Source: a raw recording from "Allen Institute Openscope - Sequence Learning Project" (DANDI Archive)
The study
Head-fixed mice on a running wheel passively watch three 2 s natural movie clips (A, B, C: greyscale close-up footage of mice and their surroundings) while a multi-plane two-photon microscope images four visual cortical areas at two depths each. Random-order sessions come before and after training sessions, which repeat A-B-C for 50 min, then give 20 min of random order. The study asks whether cortical neurons come to predict a learned sequence, and whether this is common to several areas.

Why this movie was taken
It is one excerpt of many, not chosen for its content, and may be uneventful. It shows awake male mouse 684475 (107 days; Cux2-CreERT2;Camk2a-tTA;Ai93), anteromedial visual cortex (AM), 270 µm deep, 32 min into training, repeats 322-332 of 500, after two earlier training sessions. GCaMP6f in upper-layer excitatory neurons brightens when a cell fires. Left: fluorescence, fixed contrast. Right: same field, dF/F against each pixel's median in this clip, 0% black to +70% white; steady brightness is therefore hidden. Flickering speckle is noise. 142 frames, about 0.42 s apart (four raw frames averaged), 0 to 59.26 s; 1.21 µm per pixel; smoothed, motion-corrected by the authors. Clips run back to back: A starts at -1.2, 4.8, 10.8 s and about every 6 s thereafter; B follows A by 2 s, C by 4 s. Mean running speed is 0 cm/s throughout.

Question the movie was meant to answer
Which cells, if any, change in brightness, when, and do the changes bear any consistent relation to clips A, B or C?

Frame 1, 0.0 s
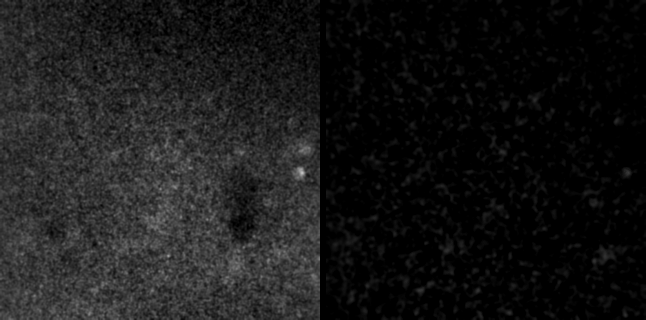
This is a sheet of upper-layer excitatory neurons in AM, a higher visual area that receives input from primary visual cortex and thalamus, among other sources. When one of these cells spikes, calcium enters through voltage-gated channels and binds GCaMP6f, which brightens quickly and then fades over hundreds of milliseconds, so each frame reports recent firing rather than single spikes. The out-of-focus haze between somata is probably neuropil, the mesh of dendrites and axons. The elongated dark gap is probably a blood vessel or its shadow, since blood carries no indicator and absorbs light.

After two training sessions and more than 300 repeats today, the experiment asks whether cells merely follow features of A, B or C, or come to signal the expected order. Adaptation, or arousal in this stationary mouse, could also change their firing.

Now, about 1.2 s into clip A, the population is mostly quiet. Two somata stand out near the edge beyond the vessel. The brighter is only slightly above its own median, suggesting weak or decaying activity; its neighbour scarcely registers in dF/F, so its brightness is near its usual level. A few other faint spots and a diffuse patch are barely above noise. One frame cannot tie any of this to A.

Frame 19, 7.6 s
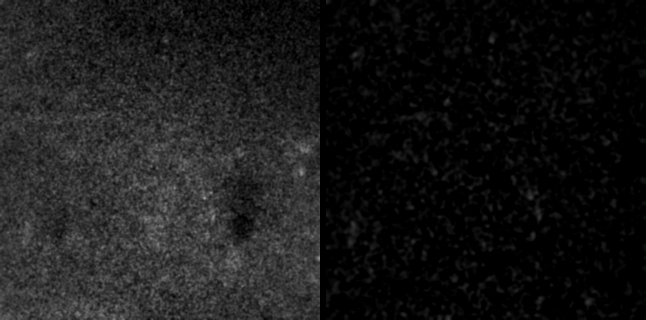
One neuron fired a strong burst that began late in C, before A could have driven it, while the population around it stayed nearly silent, the sparse activity typical of upper-layer cortex. It is the brighter of the two edge somata: near its median at 3.8 s, more than 50% above it at 4.2 s, 0.6 s before A starts, off the dF/F scale by 4.6 s and back at its median by 6.3 s. So large a transient probably needs several spikes, and its rapid loss suggests that firing stopped early in A, as calcium was pumped out.

A's opening images may have prolonged the burst but cannot have started it. Late-C image features, anticipation of A or spontaneous firing could each explain the start, and one burst cannot establish tuning.

Beside the vessel, a short row of spots, perhaps a beaded axon or a dendrite, brightens weakly in B (2.1 s), in C (3.8 to 4.6 s) and most clearly late in A (6.7 s), so no single clip explains it. The neighbouring soma shows no response.

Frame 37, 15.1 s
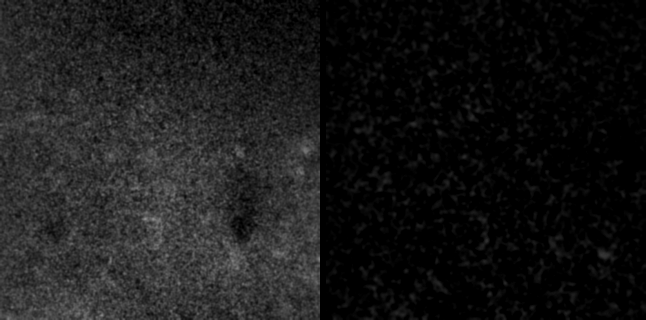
A small group of neurons fired around the C-to-A switch, some starting in C and one only after A had begun. The edge soma that burst at the previous switch joined in again: it is at its median at 10.9 s, about 35% above it at 11.3 s, 0.5 s into A, and back by 12.2 s. This burst is weaker and later than the last, which began 0.6 s before A, so the cell's timing against the clips is loose. Two bursts near successive switches make a link more plausible, though two are still few.

A second soma, near the end of the vessel, climbs steadily from 10.1 s, late in C, to a modest peak at 11.3 s, and a third, across the vessel, is already raised from 9.2 s and peaks at 10.5 s. Neither can have been started by A. Shared visual input, anticipation or a brief arousal change could recruit them together. The third soma rises again in B (13.0 to 13.4 s), arguing against exclusive tuning. A diffuse patch, perhaps out-of-focus neuropil, flickers in B, C and A alike. Early in C (15.1 s), only a weak spot stands out.

Because the order is fixed, late-C features and anticipation of A cannot be separated here.

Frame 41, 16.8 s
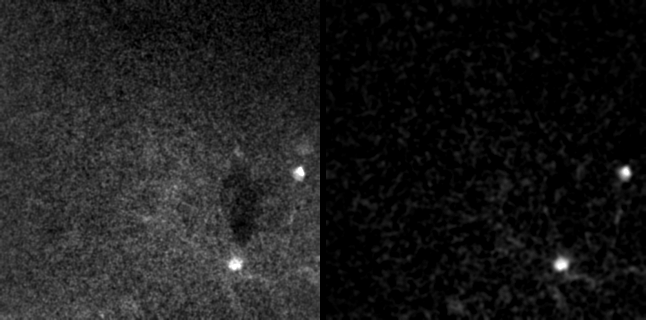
At least two neurons fired late in C, before A could have driven them. The edge soma that burst near the two previous switches rises faintly at 16.0 s, bursts by 16.4 s and is already dimmer at 16.8 s, just as A starts. The soma at the vessel's end begins weakly at 16.4 s and is strong at 16.8 s; given visual and indicator delays, its firing must also have begun during C. Faint processes now visible beside it are probably its dendrites, filled with calcium by back-propagating spikes.

The edge cell has now fired near three successive switches, twice starting in C, so a simple response to A's onset cannot be the whole explanation. Late-C image features, anticipation of A or spontaneous firing remain possible.

Beside the vessel, the spots glow weakly at 15.6 to 16.0 s, about 1 s into C, much as at 3.8 s. Their earlier activity in A and B argues against a response to C alone.

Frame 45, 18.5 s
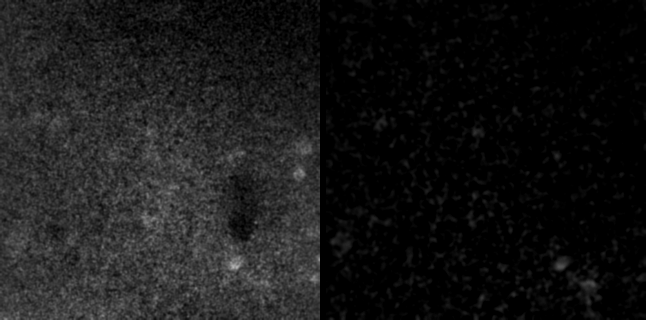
Both active neurons kept firing into the first few tenths of a second of A, then fell nearly silent well before B. The edge soma, which had dimmed by 16.8 s, rebounds at 17.2 s, so it probably fired a second volley; the soma at the vessel's end also climbs further. A's opening images could drive this added firing, but a burst that began in C could simply have continued.

The edge soma is almost at baseline by 18.1 s, whereas the vessel-end soma fades more gradually and is still slightly raised at 18.5 s. A few late spikes, a larger calcium load or slower clearance could explain its longer tail. Its faint processes disappear sooner, perhaps because thin dendrites clear calcium quickly, though their weak signal is also easily lost in noise.

A soma near the vessel-end cell, the one that climbed from late C to a peak at 11.3 s, brightens weakly at 18.1 to 18.5 s, late in A, and a cell cut by the field's edge flickers at 18.1 s. Activity here clusters around the C-to-A switch, but is not confined to it.

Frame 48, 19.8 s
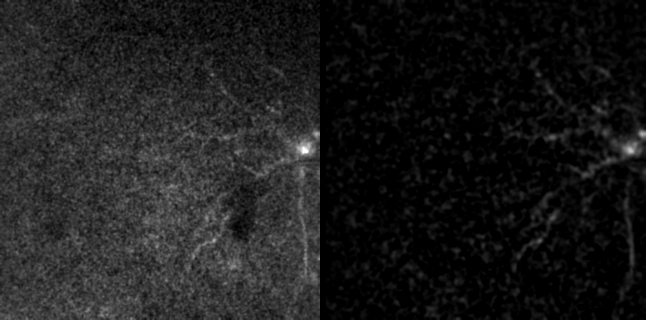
A single neuron, the neighbour of the edge soma that burst around the earlier switches, begins to fire about 1 s into B, and calcium fills its dendrites. Its soma is at rest at 19.3 s and about 30% above its median at 19.8 s, when thin branches radiate from it, one running past the vessel to about 200 µm from the soma. Back-propagating spikes open calcium channels along the branches, and thin processes gain calcium quickly, which probably explains why the tree is clear while the soma is only moderately bright. A shift in depth could also bring a tree into view, but the fine spots across the rest of the field keep their usual strength, so movement is a poor explanation.

This cell was silent through the three earlier B clips, so one event during B cannot show tuning to it.

The vessel-end cell's calcium tail is nearly gone by 18.9 s. The spots beside the vessel brighten faintly then, too soon for B to drive them, and linger at 19.3 s.

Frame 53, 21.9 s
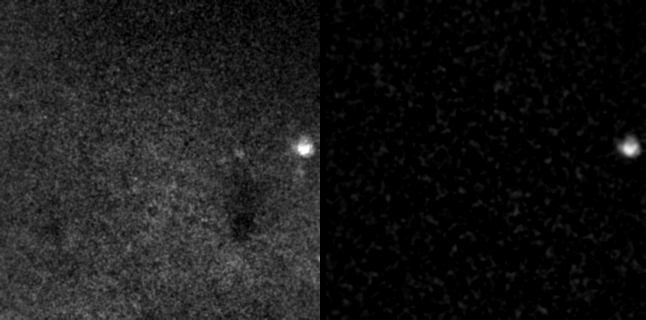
The upper edge neuron, the one that lit its dendrites at 19.8 s, fired on through B and stopped soon after C began. Its soma climbs from 19.8 s through 20.6 s, all within B, and peaks near 21.0 s, just after C starts, so C cannot have started the rise. The branches stay visible in every frame in which the soma is rising and vanish between 21.0 and 21.4 s, when it begins to fall. Thin dendrites often have faster calcium kinetics than thick ones [PMC12929537], so the tree probably reports spikes as they occur, while the larger soma holds an accumulated load. The rest of the field does not change as the branches come and go, so a depth shift is not needed.

The soma is still well above its median at 21.4 and 21.9 s, either a slowly clearing calcium load or a few further spikes. It is a different cell from the one that burst around C-to-A, so that switch and B now have activity in separate neighbours. One B event cannot distinguish a response to B from spontaneous firing or an arousal change.

The spots beside the vessel reappear at 20.6 to 21.0 s, across the B-to-C switch. They have also flickered in A, so no clip accounts for them.

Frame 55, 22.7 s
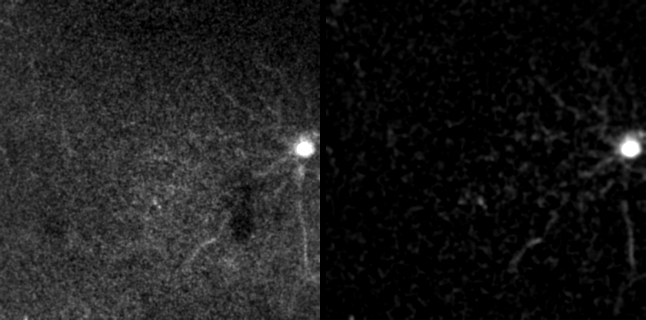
The upper edge neuron fired again late in C, on top of calcium left from its activity around the B-to-C switch. Its soma rises modestly at 22.3 s, then exceeds the top of the dF/F scale at 22.7 s, close to A's start at 22.8 s. A could have added little to that rise, so late-C features, anticipation of A or spontaneous firing remain candidates.

The cell's dendrites return at 22.3 s, as the soma turns upward, and sharpen by 22.7 s, which fits back-propagating spikes entering the tree with each renewed bout of firing. The dendrites have now lit up twice, each time while the soma was rising, and were dark between while it was bright but falling. Fixed structures elsewhere keep their sharpness, so the large somatic rise is probably real firing rather than better focus.

A few small spots far from the cell brighten too, perhaps axonal boutons or distal branches. Firing in both B and late C argues against tuning to one clip.

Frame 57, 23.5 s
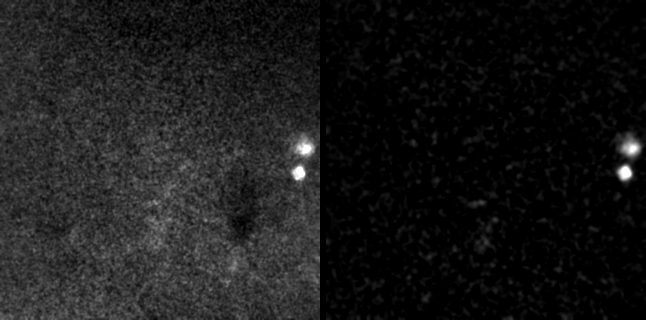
A second edge neuron, immediately beside the one that brightened late in C, has now been firing around the start of A. It is the same soma that burst at the three previous C-to-A switches. It is barely above its median at 22.7 s, strong in dF/F by 23.1 s, about 0.3 s into A, and brighter still at 23.5 s. This burst therefore began close to A's onset rather than well before it, like the one at 11.3 s and unlike those at 4.2 and 16.0 s. A response to A and loosely timed anticipation of it both remain possible.

The first neuron's calcium is fading, probably after its firing stopped. Its dendrites were dark by 23.1 s while its soma stayed bright, which again fits thin branches losing calcium sooner than the cell body.

The vessel-end cell shows no clear rise this time, so it does not join every C-to-A switch. The second edge neuron has now fired near four successive switches, the most regular activity in the field so far.

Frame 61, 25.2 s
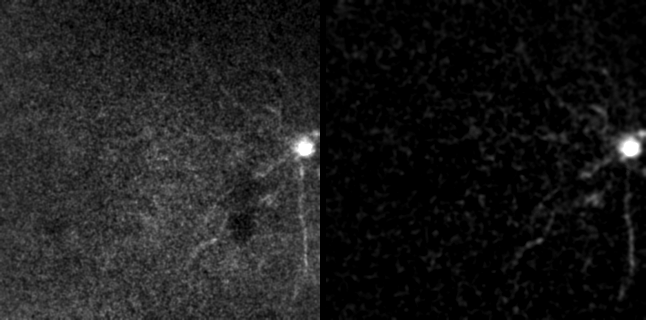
The second edge neuron's burst ended during A, while its upper neighbour began to fire again around the A-to-B switch. The second cell drops sharply by 24.0 s and is close to its median by 24.4 s, so its response covered only about the first second of A. Its neighbour fades more slowly and never reaches baseline, then turns upward at 24.8 s, just as B starts and probably too early for B to explain the turn on its own.

The jump continues at 25.2 s, off the dF/F scale, and the dendrites light up again, as they have each time this soma rises. The branches hide the second soma, which is near rest, by crossing it; fixed structures elsewhere are unchanged, so this is renewed firing rather than a change of focus. A small soma beside the vessel also seems to brighten, though one of the branches runs over it.

The tree has now lit up in B twice and late in C once. The upper cell's activity is commoner around B so far, but spans several sequence positions.

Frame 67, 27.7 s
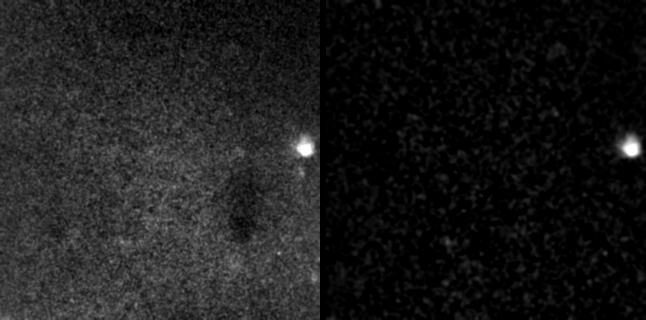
The upper edge neuron fired strongly through most of B, then largely stopped, and its calcium is still very high nearly 1 s into C. Its soma is brightest from about 25.6 to 26.5 s, then shrinks only slightly by 27.7 s. Because its core remains off scale, slow clearance of a large calcium load and some continued spiking cannot be fully separated.

The dendrites radiate most widely at 25.6 s, fade by 26.1 s and are dark by 26.9 s, while the soma barely changes. The dark vessel gap looks longer again because the bright branches that crossed it have faded; the rest of the field stays the same. Thin branches probably cleared their calcium within about a second once spiking slowed, leaving the cell body as the lasting record of the burst.

This neuron has now fired in two successive B clips, a possible B link, but its late-C burst argues against exclusivity and an arousal change remains a rival.

The small soma beside the vessel is raised at 25.2 to 25.6 s and back near rest by 26.5 s, and a cell cut by the field's edge flickers at 27.3 s, early in C.

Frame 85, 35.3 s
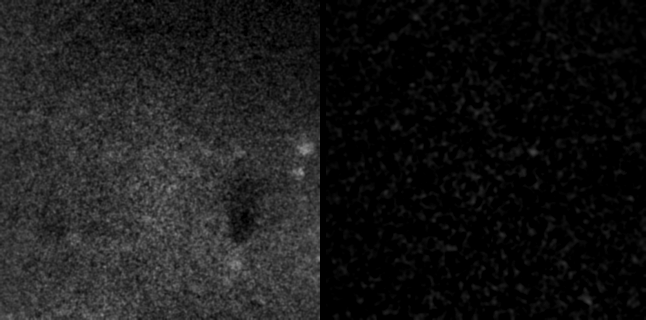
The upper edge neuron's calcium cleared over several seconds, with a time constant near 2 s, then it fired a smaller burst at the very end of B. Its soma dims from 27.7 s through the A onset at 28.8 s and is almost at its median by 31.9 s. It is raised again at 32.8 s, too close to C's start for C to be the cause, and back to baseline by 34.5 s. Its dendrites are faint at most, as a smaller burst would predict. That makes three successive B clips with added activity, although the neuron stayed at rest through the three before them.

The second edge neuron broke its run: it stays within about 10% of its median throughout, with no burst at either the 28.8 or the 34.9 s switch. Whatever drives it is therefore not reliable on every repeat, and adaptation or a change in arousal could have silenced it.

Elsewhere, a distant compact soma flashes late in A (29.8 to 30.7 s) along with the cell cut by the edge. Another soma far from the vessel brightens in B (31.5 s) and more strongly early in C (33.2 s), so B alone does not explain it.

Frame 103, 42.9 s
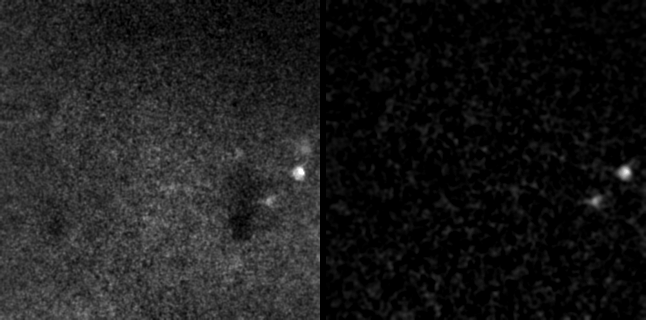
The second, lower edge neuron fired a strong burst late in C, before A could have driven it, then fired again at the A-to-B switch. It is at its median at 39.5 s, clearly raised at 39.9 s and off the dF/F scale at 40.3 s, about half a second before A begins; by 42.0 s most of that calcium has cleared. It jumps again at 42.9 s, so close to B's start that late A and early B cannot be told apart as the source. After two silent switches, its sequence-related firing has resumed, and the late-C start again favours late-C features or anticipation of A. The later rise argues against exclusive tuning.

Several other cells were briefly active in the B before this. A small soma between the vessel and the edge cells is raised at 37.4 to 38.2 s, a soma across the vessel at 37.8 to 38.7 s and one at the far edge of the field at 38.2 s. The small soma brightens again at 42.9 s, about one sequence later.

The upper neuron stays at rest throughout the B at 36.9 s, weakening its suggested B link. A distant soma flashes early in C (39.1 s), too soon to assign confidently to C.

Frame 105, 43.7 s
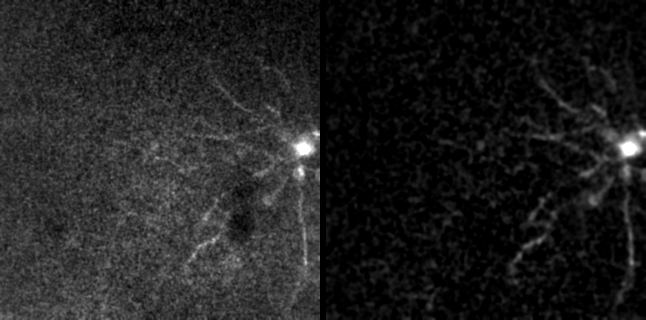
The upper edge neuron fired strongly in the first second of B, and calcium from its spikes filled its dendrites. Its soma is at rest at 42.9 s, slightly raised at 43.3 s and nearly off the dF/F scale at 43.7 s, when branches spread from it, some reaching past the vessel. The steepest somatic rise in the movie so far coincides with the brightest tree, as back-propagating spikes would produce. Fixed structures elsewhere hold their sharpness, so movement is not needed.

Just before this, the lower edge soma and the small soma by the vessel peaked at 43.3 s and then dimmed by 43.7 s. The lower cell has lost calcium this fast after other bursts, so a pause in firing is enough to explain it. The small soma has now brightened in two successive B clips, at 37.4 to 38.2 s and 42.9 to 43.7 s, a possible B link that rests on few events.

The upper cell's tree has now lit up in three B clips, though not in most. B could occasionally drive this cell, or an arousal change could; chance remains possible, so this is weak evidence for B tuning.

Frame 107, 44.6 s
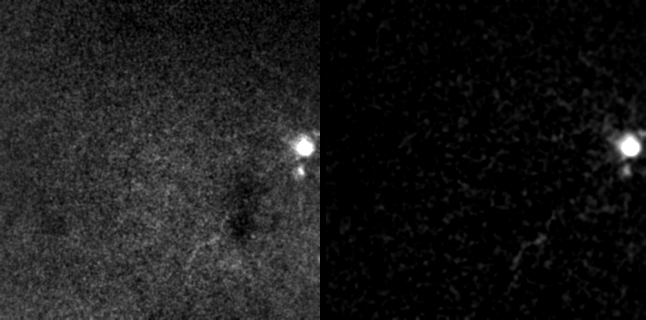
The upper edge neuron kept firing into the middle of B, then held a large calcium load as its spiking slowed. Its soma expands by 44.1 s and remains off scale at 44.6 s, just before C, so C cannot be the cause. Its dendrites are still bright at 44.1 s and mostly dark by 44.6 s, when the soma has stopped rising, which repeats the earlier pattern of branches clearing before the cell body.

The lower edge neuron fired again in the same interval: its soma recovers from about 30% above its median at 43.7 s to about 60% at 44.1 s, then falls back by 44.6 s. This is a second volley within one B clip, well away from the C-to-A switch, and it coincides with its neighbour's burst, so shared input or arousal may have driven both. The small soma by the vessel fades towards baseline.

One branch beside the vessel outlasts the others faintly. It lies near the earlier row of spots, but those spots also flickered while this neuron was silent, so they probably belong to another cell.

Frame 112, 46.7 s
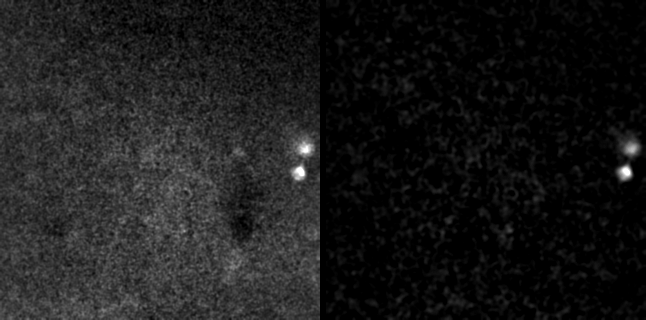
The lower edge neuron fired a strong burst late in C, while its upper neighbour's calcium drained away. The lower soma is near its median at 45.0 s, weakly raised at 45.4 to 45.8 s, then off the dF/F scale at 46.2 s, about 1.4 s into C, and already dimming at 46.7 s. A, starting at 46.8 s, cannot have caused this. A short process beside it at 46.2 s is probably a proximal dendrite. The vessel-end soma and gap stay stable through the jump, so movement is a poor explanation.

This burst comes about one sequence after the one at 40.3 s, strengthening the late-C link, though late-C images and anticipation of A predict the same timing, and not every sampled switch showed it.

The upper soma fades from about 45.8 s without its neighbour dimming, which fits calcium clearance after firing slowed or stopped; the two cells are clearly not locked together. A faint ring-shaped soma at 46.7 s barely exceeds noise.

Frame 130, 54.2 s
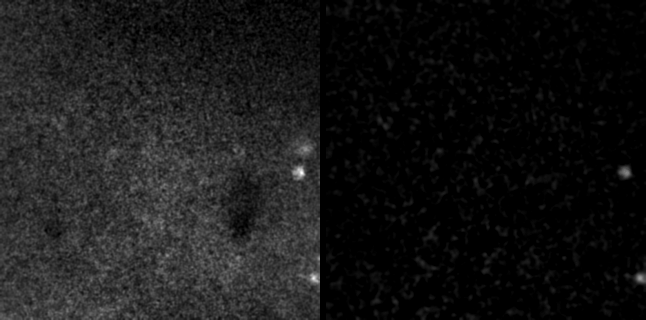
The lower edge neuron fired another strong burst around the C-to-A switch, again starting before A. Its calcium from the 46.2 s burst has nearly cleared by 47.9 s, and it stays near or below its median from 49.2 to 51.7 s. It is raised at 52.1 s and off the dF/F scale at 52.5 s, before A begins at 52.9 s, then stays there until about 53.4 s, so A's images may have prolonged the burst but did not start it. Three successive switches now carry a burst that began in C, firmer evidence for a sequence-locked response, though late-C images and anticipation of A still predict the same timing.

The upper neuron rests from 49.2 s, then fires at the end of B: its soma is about 40% above its median at 50.9 s as its dendrites light up for one frame, and it fades slowly through C. Fresh rises in this cell have now come in five of nine B clips.

A third neuron, cut by the field's edge, fires early in C (51.3 to 51.7 s), with short processes visible beside it, and again more weakly in A (53.8 to 54.2 s), so neither clip alone explains it.

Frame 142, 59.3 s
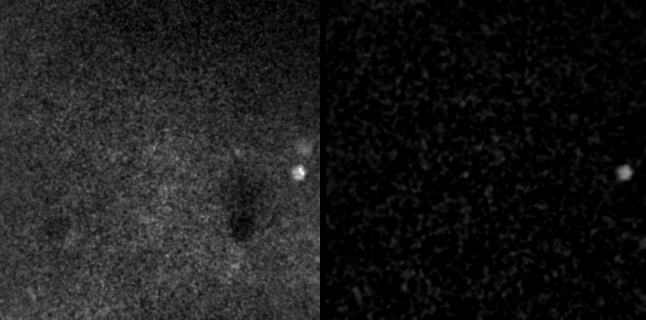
The lower edge neuron fired again around the C-to-A switch, the fourth successive switch with activity in this cell. It rises weakly late in C (58.0 to 58.4 s), slips back towards its median at 58.8 s, and then reaches about 35% at 59.3 s, 0.4 s into A. The small early rise cannot be a response to A, but the main one began after or very close to A's onset, so A's images may have driven much of it. The movie ends before its course is clear. The cell also rises weakly in B (55.9 s), so its firing is not exclusive to the switch. The upper neuron stays at rest throughout.

The edge-cut neuron's calcium drains by 55.9 s. A compact soma across the vessel flashes once at 55.1 s, about 0.2 s into B, too soon to assign it confidently to B.

Overall, the lower neuron has the most consistent relation to the sequence, with activity at eight of ten C-to-A switches and none at 28.8 or 34.9 s. A fixed order cannot separate late-C features from anticipation of A; random-order sessions could.

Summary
Upper-layer excitatory neurons in AM integrate visual, local and arousal-related input. Spiking admits calcium, GCaMP6f brightens, and the signal fades as calcium is cleared. Here most of the population stayed near baseline, and two neighbouring neurons beyond the vessel dominated.

The lower one bursts near the C-to-A switch, around 4.2-5.5, 11.3, 16.4-17.2, 23.1-23.5, 40.3, 46.2, 52.5-53.4 and 59.3 s. It is usually back near rest within 1-2 s.

The upper neuron is silent for 19 s, then fires at 19.8-21.0, 22.7, 25.2-26.5, 32.8 (weakly), 43.7-44.1 and 50.9 s. Its dendrites light up while the soma is rising and go dark before it fades, as expected if back-propagating spikes fill thin branches that clear quickly. The vessel-end neuron fires once, at 16.4-17.7 s. Other cells flash briefly, including a small soma by the vessel at 37.4-38.2 and 42.9-43.7 s.

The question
Partly. The lower edge neuron has the most consistent relation to the sequence: eight of ten C-to-A switches carry activity, all but 28.8 and 34.9 s. Five bursts clearly start in C, about 0.6-1.5 s before A (4.2, 16.0, 39.9, 45.4, 52.1 s), so A's onset did not cause those; the other three appear mainly at or just after it. It also fires in B (42.9-44.1 s, weakly at 55.9 s).

Five of the upper neuron's six rises fall in B or at its start, but in only five of ten B clips, and one comes late in C (22.3-22.7 s). That is suggestive, not established. The small soma by the vessel is raised in at least two B clips. Other cells show too few events.

About ten fixed-order repeats cannot separate late-C features from anticipation of A. In one minute of random order from this mouse five days earlier, in what looks like the same field, a soma at the lower neuron's place rises once, starting in a grey screen before C, and not at eight other C clips, seven A clips or three C-to-A pairings. Late C alone was therefore not enough then, but the match rests on position, and responses may change over days.

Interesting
1. The upper neuron's dendrites appear only while its soma is rising (19.8-21.0, 22.3-22.7, 25.2-25.6, 43.7-44.1, 50.9 s). Fixed fine structure elsewhere is unchanged then, so a depth shift is unlikely, though a very small one cannot be excluded. The tree may be the better clock for spiking. Fast imaging of soma and branches with electrical recording would test it.

2. The two edge neurons lie about 30 µm apart, yet often fire at different sequence positions (40.3 s, lower alone; 25.2 s, upper alone). Sequence-related signals could be mixed cell by cell, without local clustering. I am confident they are not locked together, but two cells cannot show organization. Trial-averaged responses against distance, across all planes, would test it.

3. The upper neuron's calcium fades with a time constant near 2 s, the lower's usually in about 0.5 s. Prolonged weak firing, a larger calcium load or different buffering could explain this. The difference is clear, its cause a guess. Simultaneous electrical recording and evoked spike trains in both cells would separate these explanations.

